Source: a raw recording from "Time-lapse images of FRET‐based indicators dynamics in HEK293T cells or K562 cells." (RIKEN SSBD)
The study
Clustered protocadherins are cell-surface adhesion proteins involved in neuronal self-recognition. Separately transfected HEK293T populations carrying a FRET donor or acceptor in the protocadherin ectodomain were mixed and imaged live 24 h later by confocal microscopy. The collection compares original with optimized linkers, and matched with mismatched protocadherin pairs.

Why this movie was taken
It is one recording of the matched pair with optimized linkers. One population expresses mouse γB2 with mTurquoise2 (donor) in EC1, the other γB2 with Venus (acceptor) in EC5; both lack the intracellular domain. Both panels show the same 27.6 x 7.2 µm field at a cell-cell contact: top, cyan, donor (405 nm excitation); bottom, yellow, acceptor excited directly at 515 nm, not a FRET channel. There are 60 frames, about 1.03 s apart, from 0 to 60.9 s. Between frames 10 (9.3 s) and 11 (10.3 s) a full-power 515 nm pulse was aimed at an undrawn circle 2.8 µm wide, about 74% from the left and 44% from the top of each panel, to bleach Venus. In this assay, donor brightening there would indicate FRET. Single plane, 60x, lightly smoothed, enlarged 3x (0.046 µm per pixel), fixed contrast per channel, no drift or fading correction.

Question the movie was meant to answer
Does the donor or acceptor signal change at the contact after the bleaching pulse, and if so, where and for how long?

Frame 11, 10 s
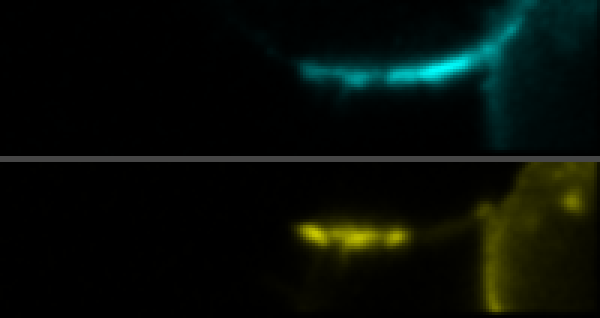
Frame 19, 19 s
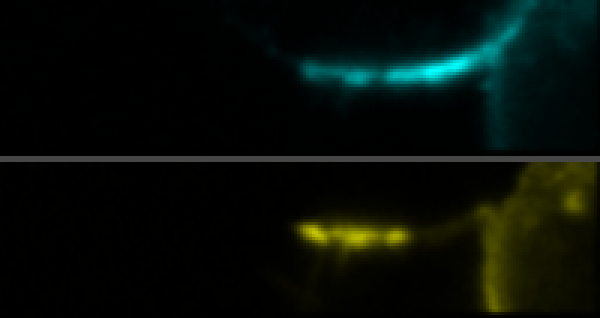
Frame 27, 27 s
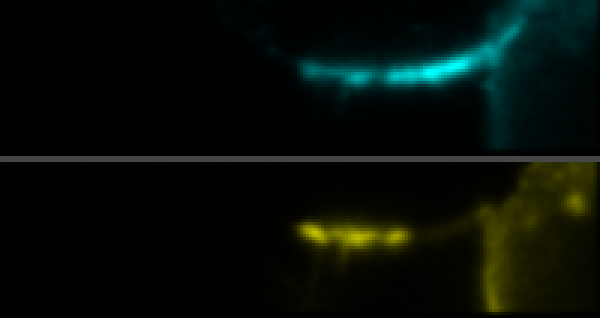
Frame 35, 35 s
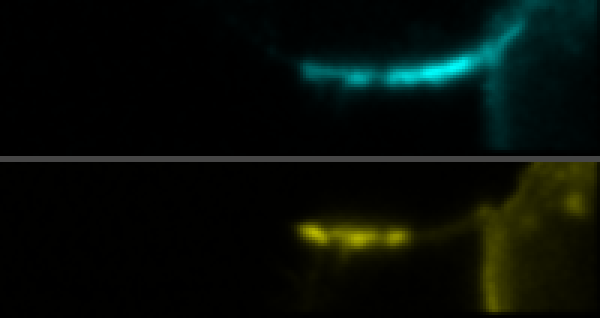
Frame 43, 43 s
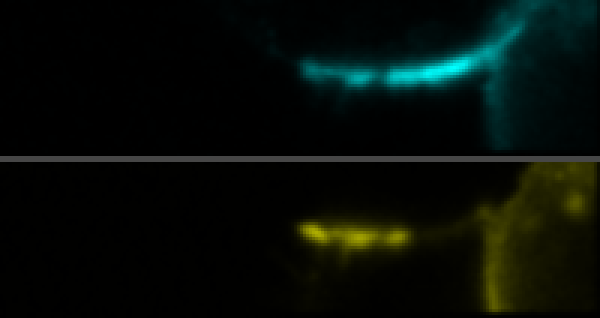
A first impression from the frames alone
Acceptor γB2 is almost non-exchanging although the intracellular domain is absent. Frames: after the pulse the Venus trace stays near a tenth of its earlier level, and its border with the spared patch stays abrupt for about 50 s while mTurquoise2 remains bright. Inference: trans bonds plus cis lattice contacts through the remaining domains retain the acceptor protein without binding through its cytoplasmic tail. The lasting donor gain does not show that donors are immobile: a donor entering from elsewhere would also become unquenched opposite bleached acceptors. Acceptor and donor mobility could therefore differ, and only the acceptor side is tested here.

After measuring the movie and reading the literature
Tailless protocadherin barely moves within cell contacts
In four of four matched cell contacts, glowing adhesion protein from next door hardly moved into a bleached stretch within 50 seconds, although it lacks the inner tail; what holds it in place was not tested.

Protocadherin γB2 glues matching cells together. Here its inner tail was removed, and a pulse fired to test for FRET doubles as a mobility experiment. What is missing comes first: no binding mutant, no full-length protein, no bleach of the same protein on free membrane and no gentler bleach are available. The movies can show how slowly the protein exchanges, not what holds it.

The observation holds. In the main movie contact Venus drops to 0.09 of its earlier level and, corrected for fading, ends at 0.11: recovery of about 1-2% in 50 s. The border with the bright neighbour moves by less than 0.1 µm and stays sharp to about 45 s; the last fit is spoiled by drift. All four matched γB2 contacts behave alike, recovering 1.2, 4.1, 1.4 and 3.4%. Diffusion fits give zero as best value in two of three contacts. The third, 190417_06, prefers 0.002 µm²/s, with widening borders and a core that rises slightly, so exchange is slow rather than absent. Every matched contact also shows a small rise in the first seconds, which may be a dye effect or a small mobile pool.

Two chimera-acceptor movies keep the gap but give 12-16% after correction. One is mostly a reference problem; the other shows a real rise in raw signal that may be exchange or spill-in. One of them shows that the method can see recovery: dim Venus inside the cell climbs from 0.25 to 0.54 beside a patch that stays dark. That control is one movie, and not membrane.

Ectodomain bonds across the gap and sideways remain the best candidate. The nearest paper opened, PMC11830823, finds an ordered zigzag of tailless but not full-length γB4 between HEK293 cells. What is added here is a live limit on exchange for tailless γB2. Two published cases warn against assuming that cadherin ectodomains suffice: tailless E-cadherin recovers fast, and LI-cadherin refills HEK293 contacts at 0.124 µm²/s. Generic slow diffusion, light damage and residual cytoskeletal hold stay open, and trans and cis cannot be separated. Nothing here applies to full-length protocadherin or to times beyond a minute. Donor mobility is not measured.

These are single-plane frames without projection or averaging; blur limits the border width but could not hide refilling of a gap this long. The source paper plots Venus over time by its Fig. 2d caption, but the passages found do not discuss exchange. Ten searches of open papers found no FRAP study of a clustered protocadherin contact, a limited search. Deciding tests: free-membrane FRAP in the same cell, cis and trans mutants, full-length protein, and several minutes at lower bleach dose.

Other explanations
1. Generic slow diffusion or corralling of this protein anywhere on the membrane. FOR: no free-membrane bleach here; non-binding E-cadherin ΔEC1ΔCyt has a 31% immobile fraction. AGAINST: that still leaves about two thirds mobile; LI-cadherin in HEK293 moves at 0.42 µm²/s outside former contacts without Ca and 0.124 in contacts. Other proteins, so indirect. Likelihood 0.15.
2. The full-power pulse crosslinks protein and freezes the spot. FOR: no low-dose control; the flanks also received light. AGAINST, weakly: bright protein just outside does not enter, and intracellular Venus recovers in one movie. Likelihood 0.1.
3. Residual hold by the cytoskeleton or endogenous partners through the rest of the protein. Untested. Likelihood 0.1.
4. Artefact (saturation, drift, imaging bleach hiding recovery). AGAINST: raw residual and spared signal fade in parallel and the gap stays dark in raw data. Likelihood 0.03.
Limit on all: turnover over minutes is not excluded; D=0.001 gives only about 2.5% recovery in 50 s.

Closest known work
Nearest: PMC11830823 (opened, first 12,000 characters; FRAP/mobility word search gave no match, but the same search also missed 'intracellular domain', which is in the text, so it is not evidence of absence): tailless γB4 forms an ordered zigzag at HEK293 contacts, called stably assembled; full length does not. Different isoform, fixed EM. Left as new: a live limit on lateral exchange for tailless γB2.
PMC8593154 (opened): source of the data; Venus time course plotted per caption, exchange not discussed in passages found.
PMC3478510 (opened at FRAP passages): LI-cadherin in HEK293 contacts redistributes fully, D 0.124 µm²/s; opposite outcome. Quotes up to 90% immobile E-cadherin in mature plaques, assumed cytoskeletal.
PMC4728362 (opened at relevant passages): tailless E-cadherin recovers fast; opposite outcome.
PMC3847041 (opened, start): N-cadherin interface mutants, assembly kinetics. PMC4660814 (opened by word search, no match): Pcdh cytoplasmic motif. PMC7505656 (not opened, abstract only): E-cadherin cis clusters on bilayers.

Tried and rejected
First reference mask for 190415_05 had 2 pixels and gave a false 9% recovery; with ridge references 1.4%.
Chimera movies, 12-16%: in 190330_04 the raw signal is nearly flat (0.100 to 0.112) and the rise comes from a fast-fading reference; in 190417_03 the raw signal rises 0.20 to 0.27 on a thin membrane beside a very bright junction, so some real exchange or spill-in is possible. Neither supports an isoform claim.
Measurements against zero exchange: 190417_06 core/spared rises 0.112 to 0.132 and its borders widen (0.45 to 0.54-0.61 and 0.42 to 0.52 µm); 190417_07 recovers 4.1% and its right border widens slightly, 0.54 to 0.59 µm; early fast rise in all four.
190330_04 as a non-binding control: rejected; its patch has little donor and may be an acceptor-acceptor contact. Edge fits there are unstable.
Free membrane beside the 190417_07 contact as a mobility control: rejected; its edge fit is unstable (0.61, 0.37, 0.46 µm).
Donor border change as donor diffusion: rejected; it follows acceptor fading.
'Third cell' was not verified.

